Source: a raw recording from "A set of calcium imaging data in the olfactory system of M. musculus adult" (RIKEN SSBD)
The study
In vivo two-photon GCaMP imaging of the adult mouse olfactory system (sensory neurons, their axon terminals in glomeruli, and mitral/tufted cells), comparing activity during nasal airflow (natural breathing, artificial sniffing or continuous flow) and during odors at several dilutions.

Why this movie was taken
One trial of a series that also includes octylamine with continuous airflow. It shows the olfactory bulb, mitral/tufted cells (dendrites in glomeruli, inferred); GCaMP variant and mouse line not recorded. Odor: octylamine 1:100; airflow: one artificial sniff per 0.6 s (both inferred). Odor times are not recorded; onset at about 54 s is an inference from the series, and the end is unknown. Both panels show the same 509 x 24 µm strip, 0.66 µm per pixel. Top: gray fluorescence, lightly smoothed. Bottom: dF/F against the 47-52 s mean, 4 µm blur: black no change, red +30%, yellow +80%, white +150% or more, blue -25%, cyan -50%. 207 frames, 0.106 s apart, each the mean of 3 scans, cover 47.0-68.8 s of a 76 s recording. No motion or bleaching correction; detector offset not subtracted. The strip is too narrow to show whole structures.

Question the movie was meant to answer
Does the calcium signal along the strip change with the odor or with the sniff cycle, and if so where, when and in which direction?

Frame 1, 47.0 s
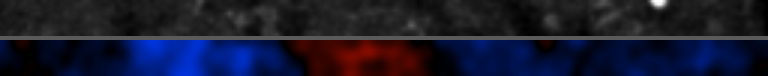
The olfactory bulb is idling on airflow before odor, and its mitral/tufted cells already show uneven calcium levels. In the mouse bulb, sensory neurons that share a receptor send their axons to common glomeruli, where they release glutamate onto the apical dendritic tufts of mitral and tufted cells. Local interneurons shape that drive by inhibiting the sensory terminals and the dendrites. GCaMP reports calcium entering the dendrites during synaptic input and spiking, and it lags and smooths the electrical activity. Airflow alone can drive this circuit, partly because some sensory neurons respond to mechanical pressure [PMC8007577], so each artificial sniff could impose a rhythm that octylamine then strengthens, suppresses or shifts in phase.

Here one stretch about 90 µm long, close to the roughly 78 µm median diameter of a mouse glomerulus [PMC12686850], sits about 10% above its own baseline mean, 15% at most. A stretch of similar length beside it is about 15% below, and much of the remainder is about 5% below. Because the baseline averages about eight sniffs, these opposite deviations could be neighbouring glomerular territories at different sniff phases, or slower spontaneous fluctuation. A single frame cannot separate these, and tissue movement could contribute. The small, very bright body at the strip's edge, perhaps a soma or a process cut in cross-section, shows no comparable departure from its mean.

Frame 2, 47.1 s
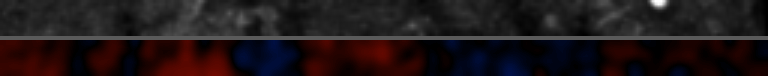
The stretch that was lowest a tenth of a second ago has largely reversed. About 60 µm of it has gone from roughly 15% below its mean to 5-10% above, and the raw fluorescence brightens there too. The adjoining 40 µm stays slightly below baseline, so the low stretch was not one uniform glomerular territory. The neighbouring elevated stretch stays up, though more weakly, while both ends of the strip move from slightly low to slightly high.

A swing this fast weakens the idea of slow spontaneous fluctuation. A sniff-driven volley of glutamate from sensory terminals could be depolarizing some tufts while others lag or are inhibited, and a fast GCaMP could report such a small rise within a frame. Pulsation or breathing moving dim neuropil through the focal plane would be the alternative, but the profiles in the tissue shift sideways by only a small fraction of a micrometre and the very bright body keeps its brightness; a small axial shift is not excluded. Recurrence every 0.6 s would support sniff locking.

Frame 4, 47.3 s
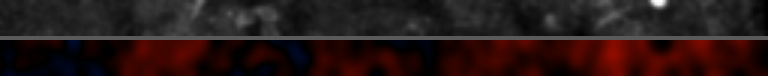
The circuit goes through a brief wave of elevated fluorescence that is staggered along the strip, as expected if glomerular territories follow the same sniff with different latencies. The 60 µm stretch that had just reversed peaks first, near 20% above its mean at 47.2 s, then loses more than half of that by 47.3 s. Its lagging 40 µm neighbour only recovers to around baseline. The territory around the very bright body rises to roughly 10-20% at 47.2 s and stays up, while the tissue beside it, toward the middle, moves only slightly above its mean. The far end, beyond the first territory, returns to its mean.

Sensory input probably reached these tufts at different times, with interneuron inhibition perhaps trimming the earlier response. The drop within 0.1 s is quick, but at this size it is within reach of a fast GCaMP. Movement is a weaker alternative: the small profiles hold their position and sharpness, and the bright body's flat dF/F argues against a global change in gain or illumination, unless its signal is saturated.

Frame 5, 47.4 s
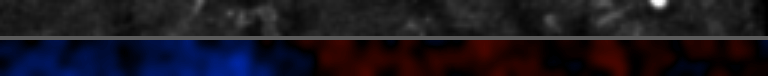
Calcium falls together across about 190 µm at one end of the strip, as expected when the airflow-driven input of one sniff fades. The 60 µm stretch that led the previous rise goes from about 7% above its mean to 7% below within one frame, and its neighbours on both sides drop with it, reaching about -10 to -15% at the lowest patch. This is quick for GCaMP, but the step is small. Tissue displacement could also produce such a fall, yet the small profiles inside this region keep their place and sharpness, which favours calcium.

Beyond a fairly sharp border the territories stay slightly above baseline, and the tissue around the very bright body slips to within 5% of its mean. The region that rose first is therefore also the first to fall, which fits staggered sniff phases among glomerular territories. In trials of this series with continuous airflow, the same tissue shows no 0.6 s rhythm before odor, so a breathing or pulsation artefact is unlikely to be the main source. Inhibition from interneurons could help to end the early response.

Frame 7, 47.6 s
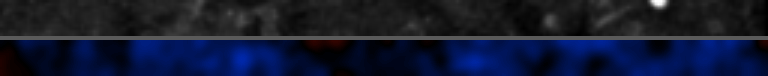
The leading territories reach the bottom of their airflow cycle and start up again, so the 0.6 s sniff rhythm is beginning to show. In the first-falling region, an area about 75 µm long sinks to roughly 18% below its mean at 47.5 s, close to its level at the start, then regains about half of that by 47.6 s. Faint puncta there fade and reappear in place, as expected if dendritic calcium falls and reloads. Beyond it, tissue that had been slightly elevated drops to about 5-10% below its mean by 47.5-47.6 s, a step behind, while a middle stretch remains near baseline.

The later decline on the far side of the border fits the same sniff reaching other glomeruli at a later phase. The middle does not take part: its elevation at the start has simply run down, which looks more like spontaneous activity than a sniff response. About one sniff period after the start, the low phase has come back in the same territory, a first, single-cycle sign of sniff locking.

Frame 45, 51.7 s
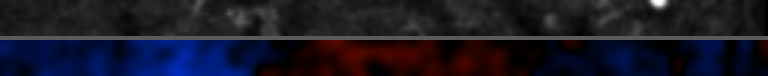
The mitral/tufted network is still in its pre-odor airflow rhythm, and the steady 0.6 s cycle now supports sniff locking. The 60 µm territory that led before, one in from the end of the strip, has the largest swing: from about 17% below its mean at 51.1 s to about 20% above at 51.3 s, and back to roughly -12 to -16% by 51.7 s. The end territory cycles with it much more weakly, by only about 6% either way, and the tissue around the very bright body follows by somewhat less than 0.1 s.

The middle territory behaves differently. It has no clear cycle, but around 51.4-51.5 s it rises to about +12% and fades, together with the tissue just beyond it; this is probably a spontaneous burst of input or dendritic activity. Airflow-driven glutamate reaching glomeruli with different strength and latency could produce the regular swings. The profiles stay in place while diffuse neuropil brightens, and in trials with continuous airflow the same tissue loses this rhythm, so breathing or heartbeat is an unlikely cause. No lasting shift in baseline is evident.

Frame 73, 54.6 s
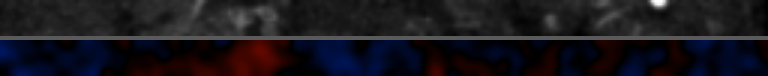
The mitral/tufted network still follows the roughly 0.6 s airflow cycle, and nothing yet marks the arrival of odor. The leading territory repeats its swing, from about -15% at 54.1 s to +16% at 54.4 s, and the tissue around the very bright body follows within about 0.1 s. A patch of small bright profiles beside the leading territory averages about +20% at its peak and is still about 8% up at 54.6 s. Those profiles brighten without changing shape, which again favours calcium over movement.

The middle 90 µm or so stays within a few percent of its mean throughout. It has had no clear sniff rhythm at any time before this, only occasional isolated rises such as the one near 51.5 s, so its flatness is its usual state and not an odor-evoked inhibition. Its glomerulus probably receives little airflow-driven input: in other work about half of glomeruli show airflow responses in sensory axons, with amplitudes that differ between glomeruli [PMC13116878]. If octylamine entered the nose near 54 s, it has not yet visibly changed dendritic calcium.

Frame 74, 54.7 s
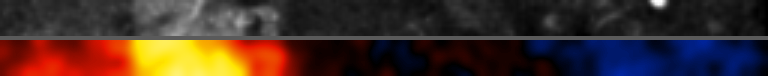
Odor excitation has probably arrived: within about 0.1 s, mitral/tufted neuropil across roughly 190 µm at the leading end gains far more calcium signal than in any sniff noted so far. A central stretch of about 65-75 µm, the width of a glomerulus, jumps from near its mean to about +90%. The end territory lags, going from about -3% to +23%, and the small bright profiles on the other side reach about +40%.

The rise comes near the expected sniff trough, so it is not simply the airflow swing enlarged. Octylamine probably drove a synchronous glutamate volley from sensory axons. Diffuse neuropil brightens while the oblique process and rounded profiles stay in place, and the strong stretch has a sharp edge, so this is calcium and not movement.

Beyond this region the middle stays near baseline, still silent. Tissue around the very bright body is about 10% low, the same level as in its ordinary sniff troughs, so lateral inhibition need not be invoked.

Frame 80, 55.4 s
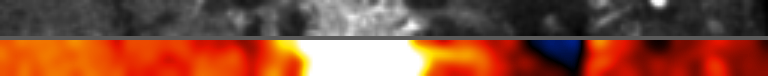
Octylamine recruits the mitral/tufted network as a staggered sequence of glomerulus-like territories. The end territory and its neighbour, each about 75 µm wide, peak near or above +130% at 54.8-54.9 s. A smaller patch past the middle rises with them. The middle territory lags by 0.2-0.3 s, passes +150% by 55.1 s, and is still brightening in the raw signal at 55.4 s, when the first two have fallen to about +35-50%. Dark gaps, plausibly juxtaglomerular cell shells, separate the responders, while fine dendrite-like processes brighten in place; that strongly favours calcium over movement.

The delay may reflect lower receptor affinity, slowly building input or early inhibition released later. Interneuron inhibition or receptor adaptation could curtail the early responders. The middle was late, not unresponsive, as 54.7 s suggested. Tissue around the very bright body rebounds to +60-80% before fading, so its earlier dip was brief; a roughly 25 µm patch beside it stays near or below baseline, possibly inhibited.

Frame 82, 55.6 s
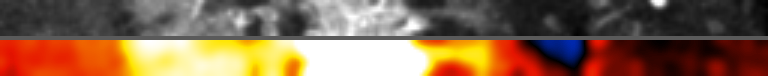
The second territory from the leading end fires again, about 0.7 s after its first odor response, as expected if the next octylamine-laden sniff brings a new glutamate volley. Its mitral/tufted neuropil jumps from about +35-45% to roughly +90-100% by 55.5 s, then climbs more slowly past +110%, and brightens in place in the raw signal. The small bright profiles beside it rise too. This weakens lasting receptor adaptation as the reason for its earlier fall, which now looks like the gap between sniffs.

The end territory rose with it last time but now stays near +35-50%, with a sharp border between them. They are therefore probably separate glomeruli, the end one later, adapted or inhibited this cycle. The middle is beyond the dF/F display limit, but its raw fluorescence is still climbing, to more than four times its resting level, so its drive has not yet peaked between sniffs.

Tissue around the very bright body drops to about +5-15%, while the core of the patch beside it stays about 15% below its mean, consistent with a sustained loss of input or inhibition, although its dim signal makes the size of the drop uncertain.

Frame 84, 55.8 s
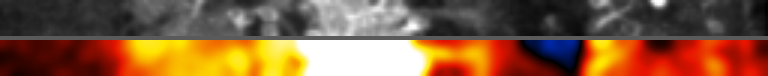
The second odor cycle passes along the bulb: as the leading territories lose calcium, mitral/tufted neuropil around the very bright body gains it. That tissue jumps from about +5-10% to +30-40% within one frame, then holds. The oblique process and a rounded profile brighten in place, reaching roughly +60-80% and +50%, which supports calcium over movement. The rise starts about 0.2 s after the second territory's, echoing the delayed rebound of the first odor cycle, so the tissue is probably sniff-driven at a later phase, through slower sensory input or release from early inhibition.

The second territory has fallen from about +120% to +70%. The end territory sinks to about +10% without a second peak, so lateness now looks less likely than adaptation or inhibition. The middle remains saturated on dF/F, but its raw signal has passed its maximum and begins to ease, consistent with prolonged drive that also dips between sniffs. The suppressed patch stays 10-15% below its mean despite rising tissue beside it, favouring a local, sustained effect.

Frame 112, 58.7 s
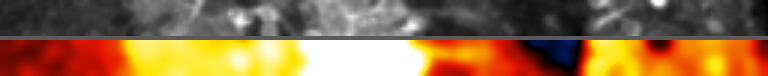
Octylamine drive has settled into a maintained, sniff-locked state, about 4 s after odor probably arrived. The second territory's mitral/tufted neuropil still swings from roughly +35-45% to +115-130% each cycle, so its input shows little adaptation. The end territory dips and rises in phase with it, but only from about +5% to +30-35%. In trials of this series with continuous airflow the second territory keeps its large odor cycle while the end territory stays nearly flat, so this weak rhythm probably owes more to each puff of airflow than to octylamine, whose early drive of the end glomerulus has adapted or been inhibited.

Tissue around the very bright body still cycles, from about +5-15% to +45-60%, roughly 0.14 s behind the second territory, supporting a stable phase difference during odor. The middle territory remains above +150% on the display, but its raw signal also rises and falls with each sniff, about 0.1 s after the second territory, and its peaks have eased from about +300% to +230%. The suppressed patch stays below its mean but varies from about -25% to -5%, suggesting sniff-modulated rather than constant suppression, though neighbouring out-of-focus signal could contribute.

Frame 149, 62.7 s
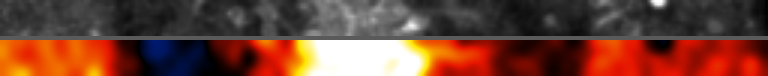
Octylamine drive has probably ended near 60.8 s, and each territory shows a different after-response. The second territory, still peaking near +95% at 60.4 s, misses its next sniff and sinks to about -20 to -25% from 61.2 s, staying there through the following sniff too; only at 62.1 and 62.8 s does a weak peak return, to +2 and +17%. The small profiles beside it decay from near +120% to about +20%. The end territory never stops cycling and peaks higher, near +50%, so airflow continues and bleaching is not the general cause. Post-odor inhibition or reduced sensory release could hold the second territory low.

The middle collapses as a whole, from about +160% at 60.6 s to +30-35% at 61.6 s, then rebounds in two sniff steps to about +90% and +175% by 62.6 s. This is too large for an ordinary sniff cycle; a sniff carrying residual odor, release from inhibition, or rebound excitability could explain it, so the low affinity I suggested at 55.4 s is not established. Tissue around the very bright body also dips, just below baseline at 61.3 s, then recovers to about +50%. The suppressed patch returns to or slightly above baseline as the drive stops, suggesting that its suppression depended on the odor.

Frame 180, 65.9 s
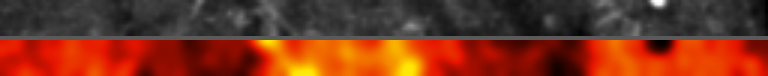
The bulb is returning toward its pre-odor airflow rhythm, though mitral/tufted calcium remains above baseline in several territories. The middle territory has lost most of its odor response, falling from above +150% to about +40-65%, with a shallow sniff ripple that peaks about 0.25 s after the second territory. Residual odor, slow clearance of dendritic calcium or persistent network activity could sustain what remains.

The second territory now swings from about -6% at 65.5 s to near +28% at 65.8 s, as wide as before odor but sitting slightly higher. The depression at 62.7 s was therefore temporary, as expected if post-odor inhibition or synaptic depression has lifted, and its oblique process again brightens in place. The end territory cycles much more strongly than before odor, about +25 to +55%, and rises roughly 0.1 s earlier. Tissue around the very bright body ranges from about +10 to +45% and now runs about 0.2 s behind the second territory.

The order of the territories is the same as before odor, but their spacing has widened: the end led by only about 0.03 s and the bright-body tissue trailed by about 0.06 s then. The odor has therefore left the timing as well as the strength of airflow responses changed. Recovery in one territory alongside decay in another argues against bleaching or uniform focus drift.

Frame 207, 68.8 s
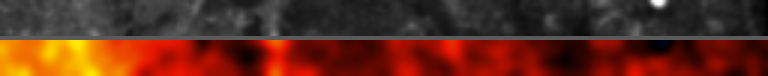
The odor response is largely gone, and the mitral/tufted network is back to following each sniff, though with a changed balance among glomeruli. The middle territory has fallen from about +40-65% to roughly +15-20% with little ripple, as expected if residual octylamine has cleared and dendritic calcium has been removed. A narrow process-like band at its border stays near +30%, so recovery is incomplete.

The end territory instead cycles from about +30% at 68.5 s to +65% at 68.7 s, far above its pre-odor range of about ±6%, and its peaks are still slightly higher than at 65.9 s. In trials with continuous airflow it shows no such cycle after odor, so this is a strengthened response to each sniff; relief from presynaptic inhibition or rebound excitability could explain the gain, and a focus shift could at most add to the slow rise. The second territory swings from about -7% to +25% roughly 0.1 s later. Tissue around the very bright body peaks near +50% at 68.5 s, about 0.2 s after the second territory's 68.3 s peak, so its low signal at 68.8 s is a sniff phase rather than lost drive. The order of the territories has outlasted the odor, but with delays two to three times longer than before it.

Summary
Sensory axons sharing a receptor release glutamate onto mitral/tufted dendrites in glomeruli, while interneurons shape that drive. GCaMP reports the resulting dendritic calcium. From 47 to 54.6 s, neuropil swung by about ±15-20% in the second territory and ±5-10% in most others on a 0.6 s cycle, probably airflow drive; the middle territory had no clear cycle, only occasional isolated rises. At 54.7 s the second territory brightened sharply, the end territory followed about 0.1 s later, and both soon peaked near or above +130%. The middle came 0.2-0.3 s after the second and exceeded +300% by 55.6 s. Tissue around the very bright body rose at about 55.0 s, and a small patch beside it fell below baseline.

By 58.7 s the second territory fired with each sniff, the end territory had weakened, and the middle stayed high with a sniff ripple. Near 60.8 s odor drive probably ended: the second territory fell to about -20 to -25% for two sniffs, bright-body tissue briefly dipped, and the middle collapsed to about +30%, then rebounded to +175% at 62.6 s. By 68.8 s most odor excitation had gone, but the end territory cycled from +30 to +65%, above its pre-odor range.

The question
Answered in most respects. The odor-related change is clear: increases begin at 54.7 s in the second territory, then the end, then the middle, while the patch beside the bright body decreases by about 10-20% (55.4-60.5 s). Exact latency from odor onset and offset cannot be given without valve times. Sniff-period modulation is present before, during and after odor everywhere except the middle before odor. Breathing or pulsation is an unlikely cause: profiles hold their place, and in two continuous-airflow trials of the same strip the 0.6 s rhythm is absent before and after odor. It reappears there during odor, presumably because the odor is pulsed, so the odor-period rhythm need not come from airflow alone. Tissue around the bright body trails the second territory by about 0.06 s before odor, 0.14 s during it and 0.2 s after it. Saturated dF/F hides the middle's rhythm, but raw fluorescence shows it.

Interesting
1. The whole middle territory falls to about +30% by 61.6 s, then rebounds for about a second. This could be odor offset followed by release from inhibition, or a sniff carrying residual odor. I am confident of the dip and rebound, but not the cause; a smaller rebound occurs in two of the three other trials, so it is variable. Repeated trials with recorded valve times and a photoionization trace would test it.

2. The territories adapt differently, and odor leaves the airflow response altered: the second keeps large sniff-locked responses and is then briefly depressed, while the end one weakens within a second and later responds more strongly to each sniff, with wider phase delays along the strip. The widening and the stronger end response recur in the other periodic trial, so confidence in them is good; the mechanism (presynaptic inhibition and its release) is a guess. Imaging sensory terminals and dendrites together, with GABA-B blockade, would separate input from circuit effects.

3. A patch about 30 µm wide is suppressed during odor and recovers at offset, in all four trials. Local inhibition is one explanation, but in other work suppressed mitral/tufted calcium was nearly always matched by less glutamate input [PMC8059884]. Confidence in the suppression is moderate to good, in its size low because the patch is dim and the detector offset uncorrected. Glutamate and calcium imaging together, with local GABA-A blockade, could test it.

